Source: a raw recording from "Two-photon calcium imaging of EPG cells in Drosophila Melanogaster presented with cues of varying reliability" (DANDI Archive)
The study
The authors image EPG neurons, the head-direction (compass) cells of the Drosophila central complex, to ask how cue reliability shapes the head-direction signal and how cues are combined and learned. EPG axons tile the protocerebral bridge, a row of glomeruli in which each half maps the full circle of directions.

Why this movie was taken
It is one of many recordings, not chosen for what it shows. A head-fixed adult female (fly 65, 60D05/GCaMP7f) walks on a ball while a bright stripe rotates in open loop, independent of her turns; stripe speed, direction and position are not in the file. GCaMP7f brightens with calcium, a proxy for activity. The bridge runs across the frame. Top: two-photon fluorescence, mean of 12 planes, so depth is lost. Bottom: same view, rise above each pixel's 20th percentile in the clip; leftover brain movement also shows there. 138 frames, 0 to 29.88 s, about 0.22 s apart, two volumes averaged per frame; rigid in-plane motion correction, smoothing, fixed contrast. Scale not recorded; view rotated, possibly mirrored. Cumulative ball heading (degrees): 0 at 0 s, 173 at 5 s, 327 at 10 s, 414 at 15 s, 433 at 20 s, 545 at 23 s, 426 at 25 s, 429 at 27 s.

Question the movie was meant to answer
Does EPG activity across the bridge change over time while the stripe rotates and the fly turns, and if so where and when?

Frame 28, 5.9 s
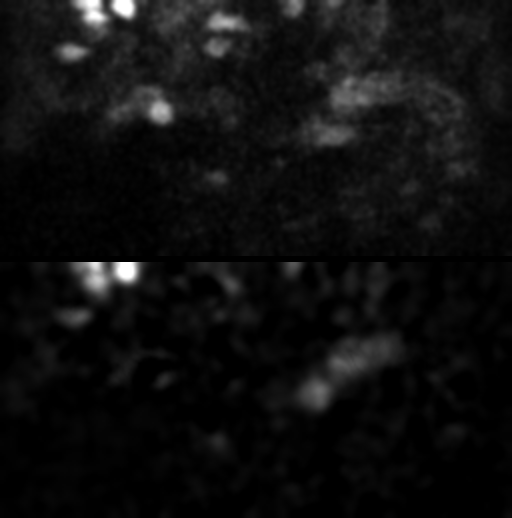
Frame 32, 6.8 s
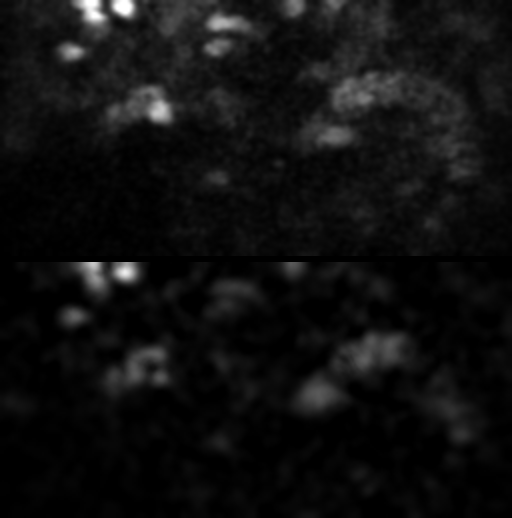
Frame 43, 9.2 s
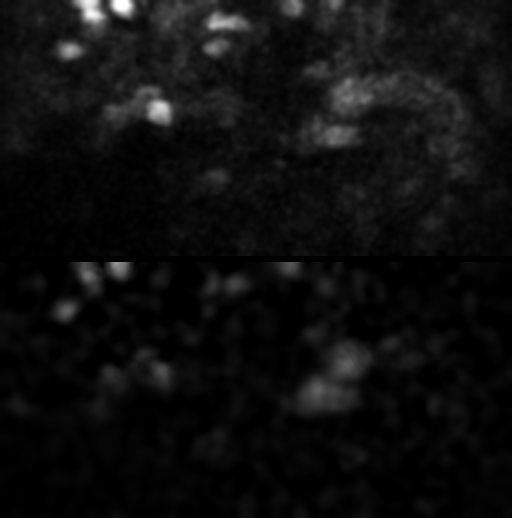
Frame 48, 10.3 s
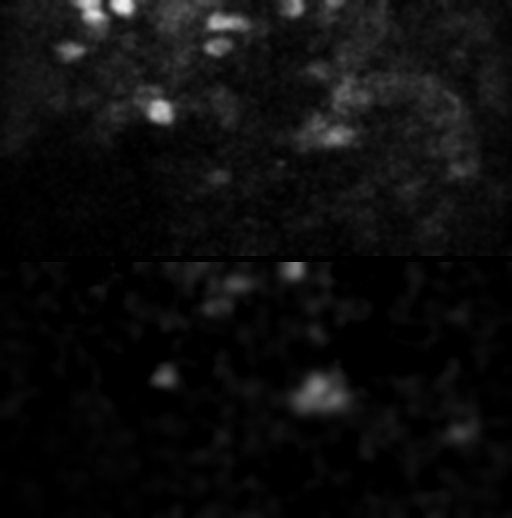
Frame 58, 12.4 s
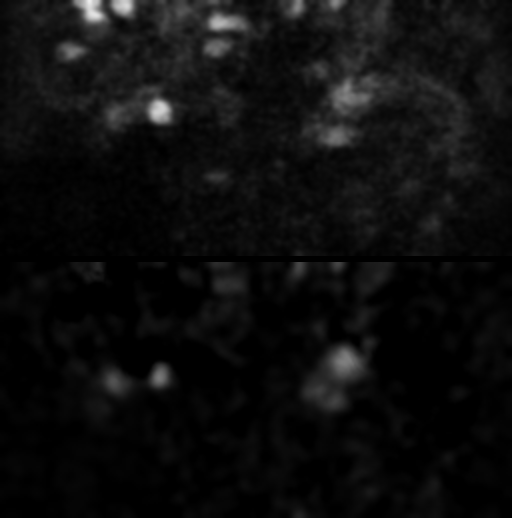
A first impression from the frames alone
Off-bridge spots, probably EPG cell bodies, light up in a heading-dependent order, with two groups in roughly opposite phase. Frames: the spots near the cluster rise while the bump is mid-arc, are almost absent from 10.0 to 11.8 s when it sits at the map's edge, and return one by one. Within the brightest pair, the spot farther from the midline leads at 15.3 to 16.1 s. The other outlasts it as the bump advances laterally, at 25.5 to 27.3 s. Spots nearer the midline do the reverse: they stand out at about 9 to 11 s, when the first group is silent. One of them is already visible from 5.9 to 7.6 s, so the opposition is not strict. Known: each EPG cell has a single preferred direction. Inference: if these are somata, they give a second readout of the compass, including directions whose bridge glomeruli are too dark here. Opposite-signed changes are also hard to explain by one global loss of focus, although tilt could do it.

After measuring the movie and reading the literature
Probable compass-cell bodies brighten with encoded direction
In two recordings of one fly, three bright round spots beside its compass-cell axons, probably cell bodies, dim whenever the axon activity sits at one end of its map, while three spots nearer the midline brighten slightly, though tissue moving in depth has not been ruled out for the second group.

Each compass neuron in the fly brain has one cell body and one preferred direction. This movie was taken for their axons in the protocerebral bridge, but it also shows bright round spots off the bridge. Two tests that would settle their meaning cannot be run here: depth in single planes, and tracing of spots to glomeruli.

In this movie three of three spots beside the short cluster fall by 17-23% when the activity bump is at the medial end of the arc, and three of three midline spots rise by 6-21%. Bump phase explains 80-91% of the variance of the first group, but only one of three midline spots exceeds background discs. The first reader's order is visible: A1 recovers from 11.8 s, A2 only from 14.8 s.

The same fly's other recording repeats the sign in six of six spots. Tuning fitted in the main movie predicts it with r 0.72-0.88; the reverse gives 0.38-0.95. This is weaker than it sounds. The second recording is nearly one-dimensional, and a model from an untuned spot predicts A2 equally well, so the repeat supports the sign, not each spot's direction. A1's direction repeats; the order of A2 and A3 reverses. A1 also stays dim in that movie for seconds after the bump has returned to mid-arc.

The mean over 12 planes could create part of this, because a cell sliding out of the imaged depth looks like a cell falling silent, and overlapping cells merge. Components of the static background explain most of group A and transfer well. After removing them, A1 and A3 keep their phase link in both directions; A2 does so in one; C1 loses it and B1 and B2 are weak. Opposite tuning of the midline group is therefore likelier than not, but unproven. Averaging two volumes cannot produce changes lasting seconds. The 30 s excerpt leaves only one or two excursions per clip.

In four other flies, 11 of 25 hand-placed spots exceed background and 9 also predict across halves, clearly in two flies. A pooled hint that neighbours share directions is post hoc and omits two flies.

Compass cell bodies following the compass is expected. Grouping by direction is also expected in outline, since four lineages serve medial to lateral glomeruli. The source paper masks the bridge, and I found no mention of cell bodies in the passages searched. What remains new is modest: a probable cell-body readout already present in these recordings, to be confirmed in single planes.

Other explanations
1. Depth change or tilt coinciding with the bump (35% for the midline group, 12% for group A). For: four static-background components explain 73-78% of group A in the main movie and transfer at r 0.29-0.78 across the six spots; for C1 and B1 they do as well as or better than phase in 087-to-main (0.78 v 0.65, 0.51 v 0.48). They may contain out-of-focus GCaMP. Against: A1 and A3 survive removal in both directions; group A spots differ in time.
2. Bump strength (5%). For: it fits A2 with R2 0.86 in the main movie and transfers for A3 (0.49, 0% of shifts). Against: fails for A1 (-0.03) and A2 (0.24), negative for the midline group.
3. Spill from the bridge (3% for fly 65): spots are tens of px away and persist after ring subtraction. Less excluded for the tuned spots near bridge ends in flies 064 and 012.
4. Bleaching or saturation (under 5%): signals recover; saturation only clips A2.
5. Labelled cells other than EPG (10%): identity not shown.

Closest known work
Nearest opened: PMC6386519. EPG and other columnar neurons come from four neuroblast lineages per side, DM1 serving the most medial and DM4 the most lateral glomeruli. Same: predicts that grouped cell bodies share bridge positions. Differs: anatomy and birthdating, no activity.
PMC5440168 (passages): single P-EN somata recorded electrically show heading and turn tuning. Same: direction read at the soma. Differs: P-EN not EPG, not calcium, one cell at a time.
PMC9477501 (passages): DM1-DM4 cell-body clusters in EM, no activity.
PMC12724720, PMC10881393, PMC5385387: opened; no matching soma-calcium result in passages returned.
Memory only, untested: whole-cell recordings from EPG somata show heading tuning (Fisher 2019).
Left as new: soma calcium of several probable EPG cells read beside the bridge bump, in one fly twice; the spatial grouping is only a hint.

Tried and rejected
Amplitude-only model: rejected for 5 of 6 spots, not for A3. One shared time course: rejected by structured residuals. Depth proxy: rejected for A1 and A3, not for A2, B1, B2 or C1 in both directions. Reproducible order within group A: only A1's direction repeats. C2 (335,2) as a midline-group member: R2 0.07 in main. Treating transfer r as proof of individual tuning: withdrawn, because models from untuned spots predict as well. Literature search stopped at the cap.

